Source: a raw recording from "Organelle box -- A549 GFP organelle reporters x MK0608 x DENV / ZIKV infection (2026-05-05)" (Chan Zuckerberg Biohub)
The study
Live human lung adenocarcinoma A549 cells, each well carrying one GFP organelle marker and one mCherry virus reporter, are left uninfected or infected with dengue (DENV) or Zika virus, with the replication inhibitor MK-0608 or its solvent DMSO, and imaged in 3D.

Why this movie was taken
It is one of 16 fields of an uninfected, DMSO (vehicle) control well, for comparison with drug-treated and infected wells; nobody chose it for what it shows. Top left: GFP-SEC61B (endoplasmic reticulum), maximum projection that may not span the whole cell depth. Top right: label-free phase, one plane. Bottom left: mCherry pAL40, a DENV infection sensor; from general knowledge, not the record, such sensors are anchored in the endoplasmic reticulum and move into the nucleus when cut by the viral protease. Bottom right: merge, GFP green, mCherry magenta. Four frames, at 0, 6, 12 and 18 h after the first; cells can move, divide or detach unseen between them. 0.353 µm per pixel. Spinning-disk confocal; fixed contrast, gamma 0.7, brightest parts may saturate; no bleaching, drift or focus correction.

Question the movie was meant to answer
Without virus or drug, how do cell number, cell shape, the SEC61B pattern and the sensor's location and brightness behave over 18 h?

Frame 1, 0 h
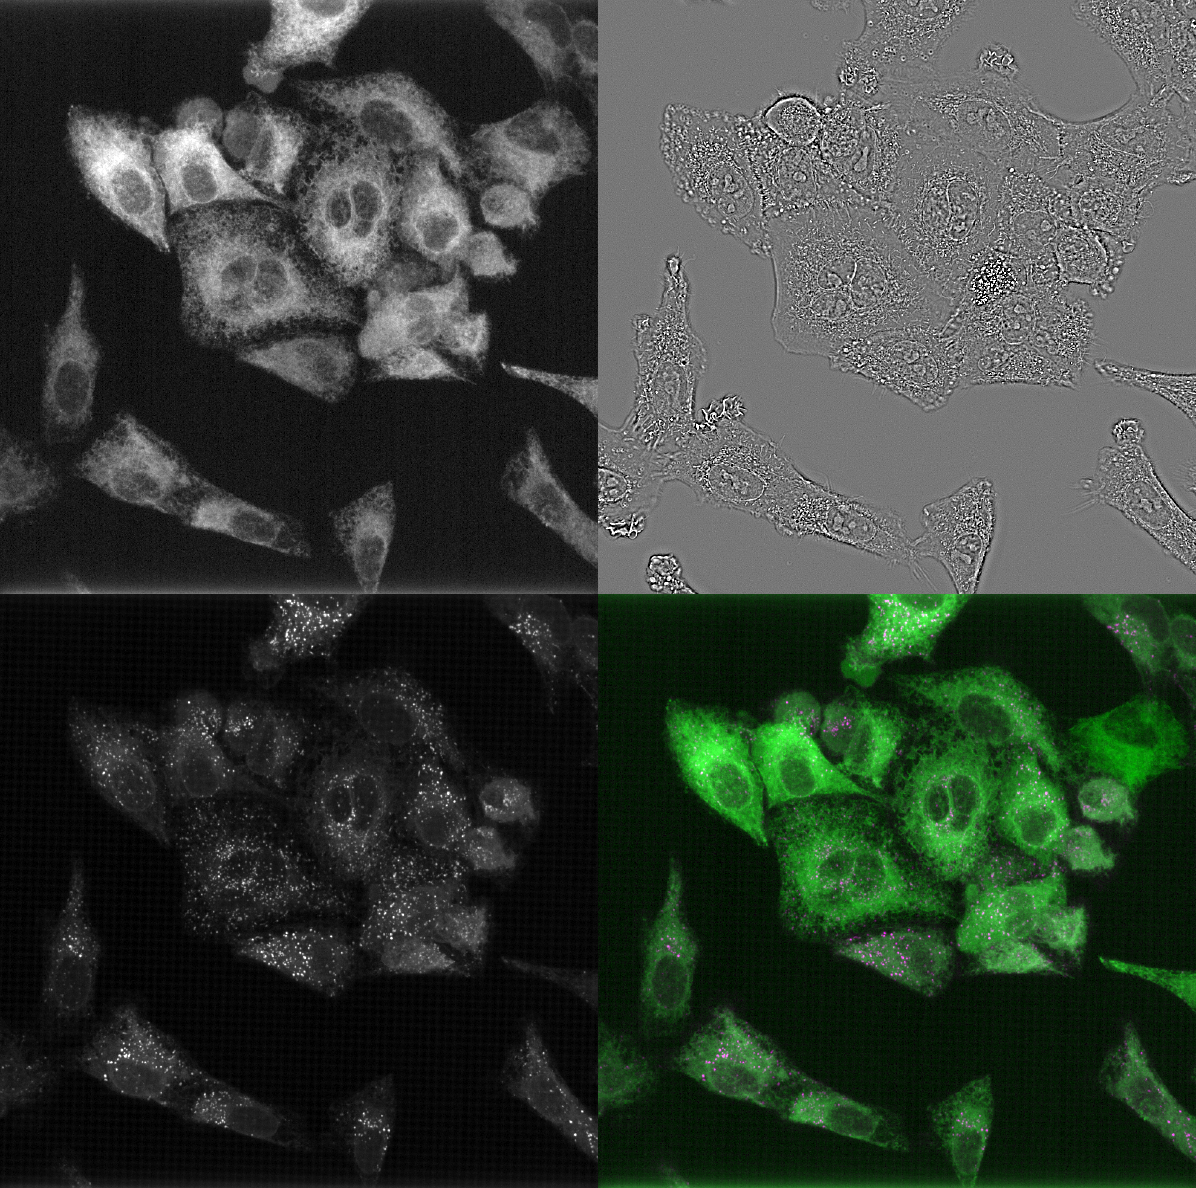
These A549 cells are an epithelial-type lung cancer line that can spread, crawl and divide on the substrate. SEC61B, a subunit of the channel that feeds new proteins into the ER, marks that membrane network, which is continuous with the nuclear envelope. Flaviviruses remodel the ER to replicate, and the DENV sensor is expected to stay anchored there until viral protease releases it to the nucleus, as a similar ER-anchored reporter does [PMC9640912]. With neither virus nor drug, this well shows how much both reporters vary on their own.

At the start most cells are well spread, some packed into an island and others elongated and nearly solitary; together they cover about 60% of the field. Their ER is dense around the nucleus, opens into a lacy mesh toward the edge and outlines the nuclear rim. Two large island cells are multinucleate: one has two nuclear profiles, and the other has three in phase, the third half hidden under SEC61B-rich ER. Failed cytokinesis or cell fusion could produce this. A few rounded cells may be mitotic, loosely attached or dying; one frame cannot tell.

Sensor signal is mostly cytoplasmic, a faint haze plus bright puncta, and nuclei of spread cells stay comparatively dark, as expected without cleavage. The puncta are probably lysosomes, where mCherry keeps its fluorescence [PMC3931630], or sensor aggregates. Reporter levels differ between cells, and one SEC61B-positive cell at the island's edge has almost no sensor, so expression is uneven before any treatment.

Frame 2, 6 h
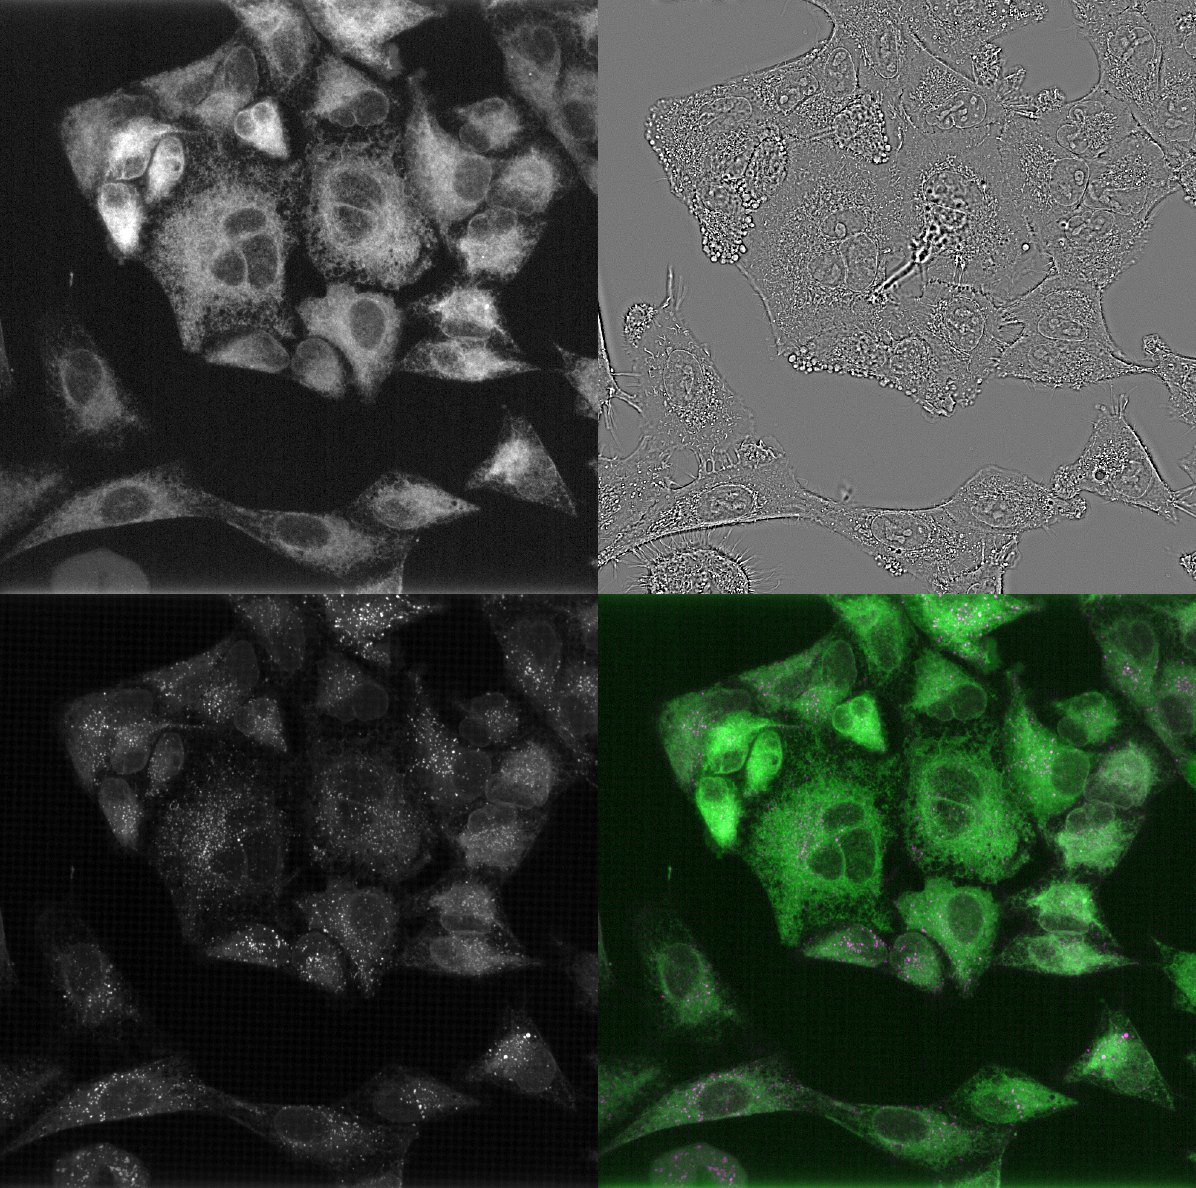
The population is growing, probably by division as well as by cells crawling in, and cells now cover about 72% of the field. Two cells with strong SEC61B on the island's flank seem to have given way to four smaller ones, similarly bright, and a weakly SEC61B-labelled, puncta-rich cell at the lower edge to two lookalikes. One of the bright four extends a thin, sensor-bearing process toward the most distant of them. Daughters inherit ER and sensor puncta, so matching levels suggest siblings, though no split was caught. Near the bottom edge, a round cell held by radial retraction fibres is probably in mitosis: its sensor puncta are excluded from a central zone where chromosomes could lie. Its dim signal in the SEC61B channel is featureless, with no ER mesh, so it may barely express the marker. Where two small rounded cells sat on the island's other flank, flatter cells with similar sensor haze now lie, perhaps the same cells respreading.

One large cell still has two nuclei and the other three, now clearly separate in the SEC61B channel, strengthening the multinucleate reading for both.

The ER remains a perinuclear mesh. The sensor stays mostly cytoplasmic and faintly rims some nuclei, consistent with ER anchoring and no cleavage. Puncta are dimmer in both large cells and across the field, by roughly a quarter for the brightest ones, while the field's diffuse haze is not; lysosomal turnover, bleaching of old puncta or focus could explain it.

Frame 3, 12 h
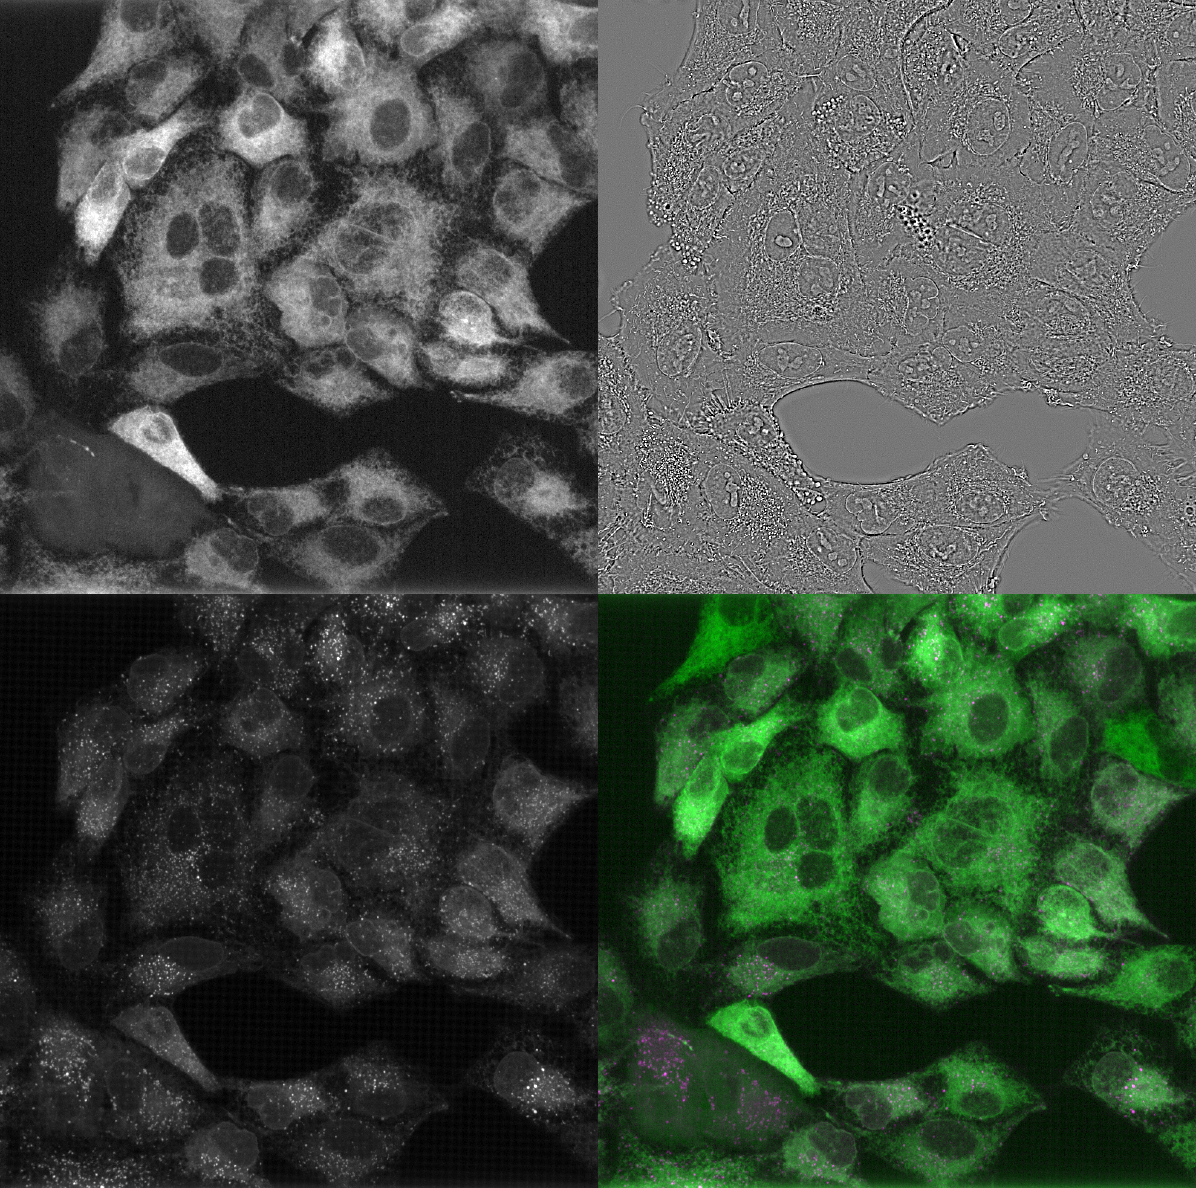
The untreated population is closing into a nearly continuous sheet, with open substrate down from about 28% to 13% of the field. Cells crawling in, spreading and dividing probably all contribute: the island now meets the lower row of cells around one enclosed gap of about 2,000 µm², and many free margins have become cell contacts. The round cell with retraction fibres has gone. Near its place lies a flat area of cell with the same dim, mesh-free signal in the SEC61B channel, one clear nucleus and probably a second, and two separate clusters of sensor puncta. The shared and unusual reporter pattern makes two respread daughters the likeliest reading, though one binucleate cell or an incoming cell is possible. The sensor faintly rims the clear nucleus, so ER is present there but carries little or no tagged SEC61B. The two puncta-rich lookalikes seem to have moved apart and spread.

The large cells keep three and two nuclei, so neither visibly divided, and their nuclear groups now lie nearly 60 µm apart, up from about 40 µm at 6 h, with smaller cells moving in between them.

A strongly SEC61B-positive cell now lines the gap, perhaps a migrant from the bright flank group. Two SEC61B-positive cells near the upper margins lack visible sensor, so uneven expression persists. Elsewhere the sensor remains cytoplasmic, punctate and rim-associated, with no nuclear build-up.

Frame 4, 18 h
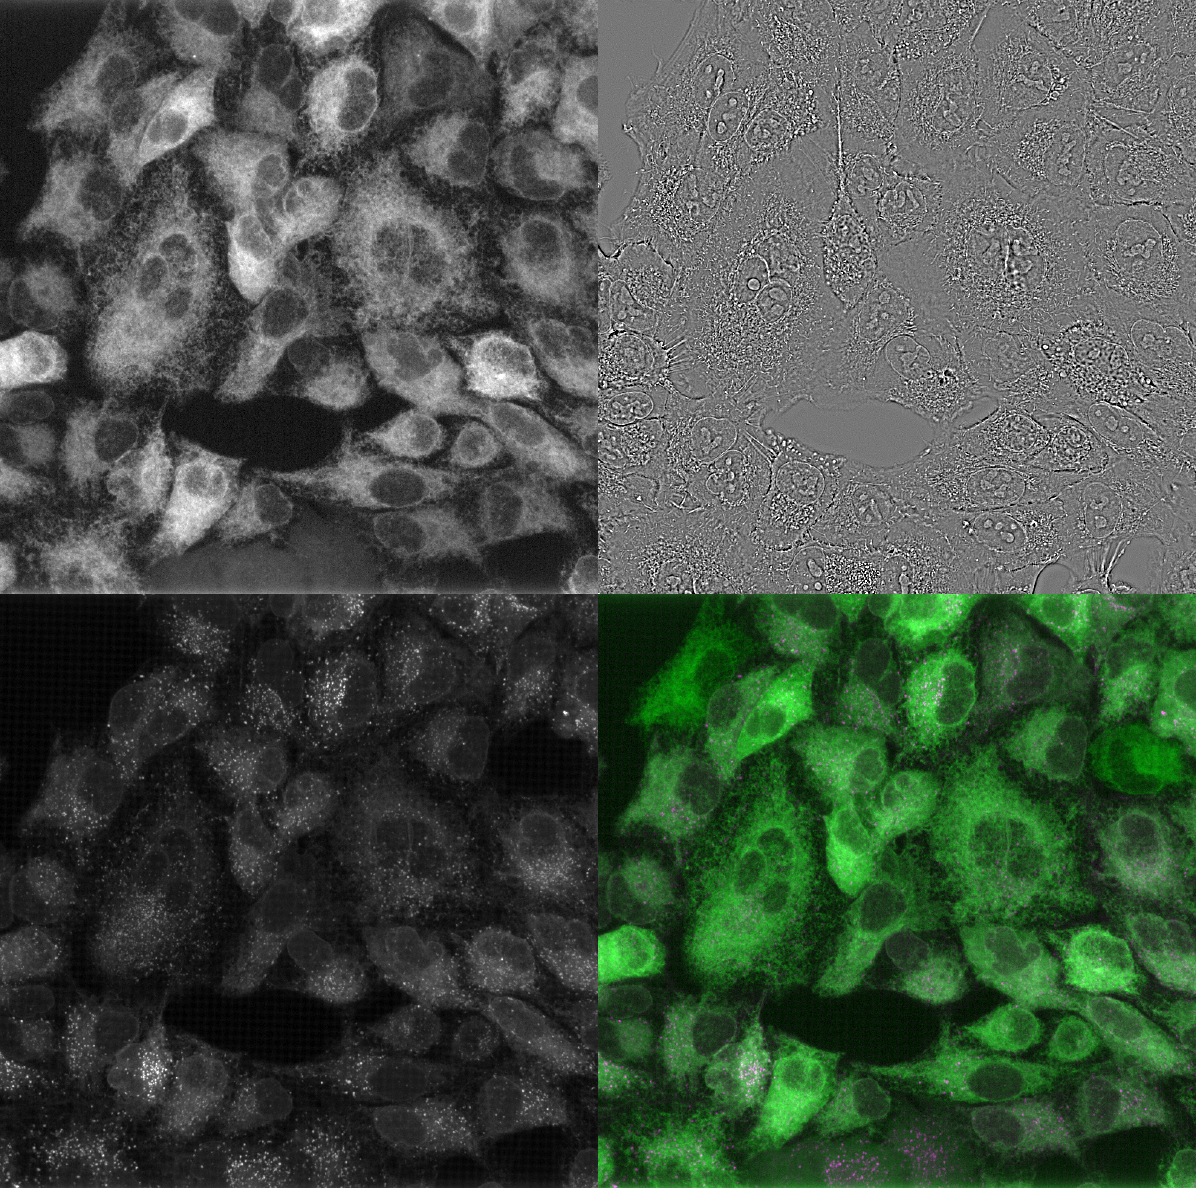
The untreated cells keep closing the sheet by spreading and rearranging, and now cover about 95% of the field. The enclosed gap has shrunk from about 2,000 to 800 µm², and cells now cover the space that was open along the island's right flank. Smaller cells now fill the space between the two large multinucleate cells, one drawn into a long process, and the large cells' nuclear groups have parted from nearly 60 to about 85 µm, so neighbours still move past each other in a crowded layer. Two small, similarly SEC61B-labelled, sensor-poor cells beside the gap may be new daughters, though migration is possible. Mesh-free, nearly SEC61B-negative cells with two nuclei and two sensor-puncta clusters lie at the lower edge, perhaps the same pair seen at 12 h, displaced.

The large cells still hold three and two nuclei. They appear to have skipped division throughout, although their ER mesh remains intact and they have changed shape. Several smaller cells also show lobed or multiple nuclear profiles, so such variation exists without infection.

The two cells near the upper margins remain SEC61B-positive without visible sensor, suggesting stable differences in expression. Elsewhere the sensor stays cytoplasmic and punctate, with faint nuclear rims and no nuclear build-up: the expected uncleaved baseline across 18 h. Its brightest puncta are about 40% dimmer than at 0 h, most of the loss coming in the first 12 h, while the diffuse haze has not fallen.

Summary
These untreated A549 cells grew from an island with scattered elongated neighbours into a nearly continuous sheet, covering about 60, 72, 87 and 95% of the field at the four times. SEC61B-labelled ER stayed dense around the nucleus, lacy toward the edge and continuous around the nuclear rim. A hand count rises from about 28 cells at 0 h to about 50 at 18 h, edge cells included. Division and immigration could both contribute. A rounded cell with retraction fibres and a puncta-free centre at 6 h was probably mitotic, with likely daughters at 12 h, and two possible sibling groups had appeared by 6 h. No split was caught here, though another field of the well shows cells with apparent metaphase plates.

By 12 h the island had joined the lower row around one gap of about 2,000 µm², which shrank to about 800 µm² by 18 h as cells spread and rearranged. Two large multinucleate cells moved apart, their nuclear groups going from about 40 µm at 6 h to 85 µm at 18 h, with smaller cells now between them; stage drift cannot explain that. The sensor remained cytoplasmic and punctate, faintly rimming some nuclei, as expected of an uncleaved ER-anchored protein.

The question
Partly answered. Cell number rises and cells become more closely packed (0 versus 18 h), but six-hour gaps hide how much comes from division. Shapes shift from isolated spindles and rounded cells toward contacting, polygonal or elongated ones, with free margins lost mostly by 12 h. The SEC61B pattern holds in all four frames in labelled cells, while its level varies widely between cells. No nuclear build-up of sensor appears: in sampled cells the nucleus stays at roughly half the brightness of the cell's own cytoplasm, with no rise over time, which is the clearest result. Sensor brightness changes: the brightest puncta dim by about 40%, most by 12 h, while the diffuse haze holds or rises slightly. Two other fields of this well and one uninfected MK-0608 field show the same puncta dimming, by roughly 20 to 40%, so it is not peculiar to this field. Bleaching, focus and lysosomal turnover cannot be separated. A few fields cannot give the spread across the well.

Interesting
1. Two large cells apparently skip division. One has three nuclei at all four times, seen first in phase at 0 h; the other stays binucleate. Failed cytokinesis or fusion before filming could explain them. I am confident about the multinucleation, less about the arrest. Test with nuclear and membrane labels, frequent imaging and DNA content.

2. Sensor and SEC61B vary independently. Some SEC61B-positive cells show sensor-channel signal no brighter than empty substrate, arguing against autofluorescence or bleed-through. Conversely, the round cell at 6 h and flat cells at 12 and 18 h carry sensor puncta but only a dim, mesh-free signal in the SEC61B channel that also fills the nuclei, perhaps autofluorescence or untethered GFP. The shared pattern suggests one lineage. Silencing or uneven integration could cause this (moderate confidence). Test with clonal lines, a lysosome dye and reporter-free cells. Sensor-negative cells would be missed as infected.

3. Bead-like protrusions are most abundant on certain cells, notably the strongly SEC61B-labelled flank cells, at 0 and 6 h. Some persist at 12 h, including on a bright cell inside the layer, and a few remain at 18 h, while the large cells' free margins are smooth from the start. They may be blebs tied to a cell's state, such as recent division or incomplete spreading, rather than to a free edge (low to moderate confidence). Test with minute-scale membrane and actin imaging, myosin inhibition and different plating densities.

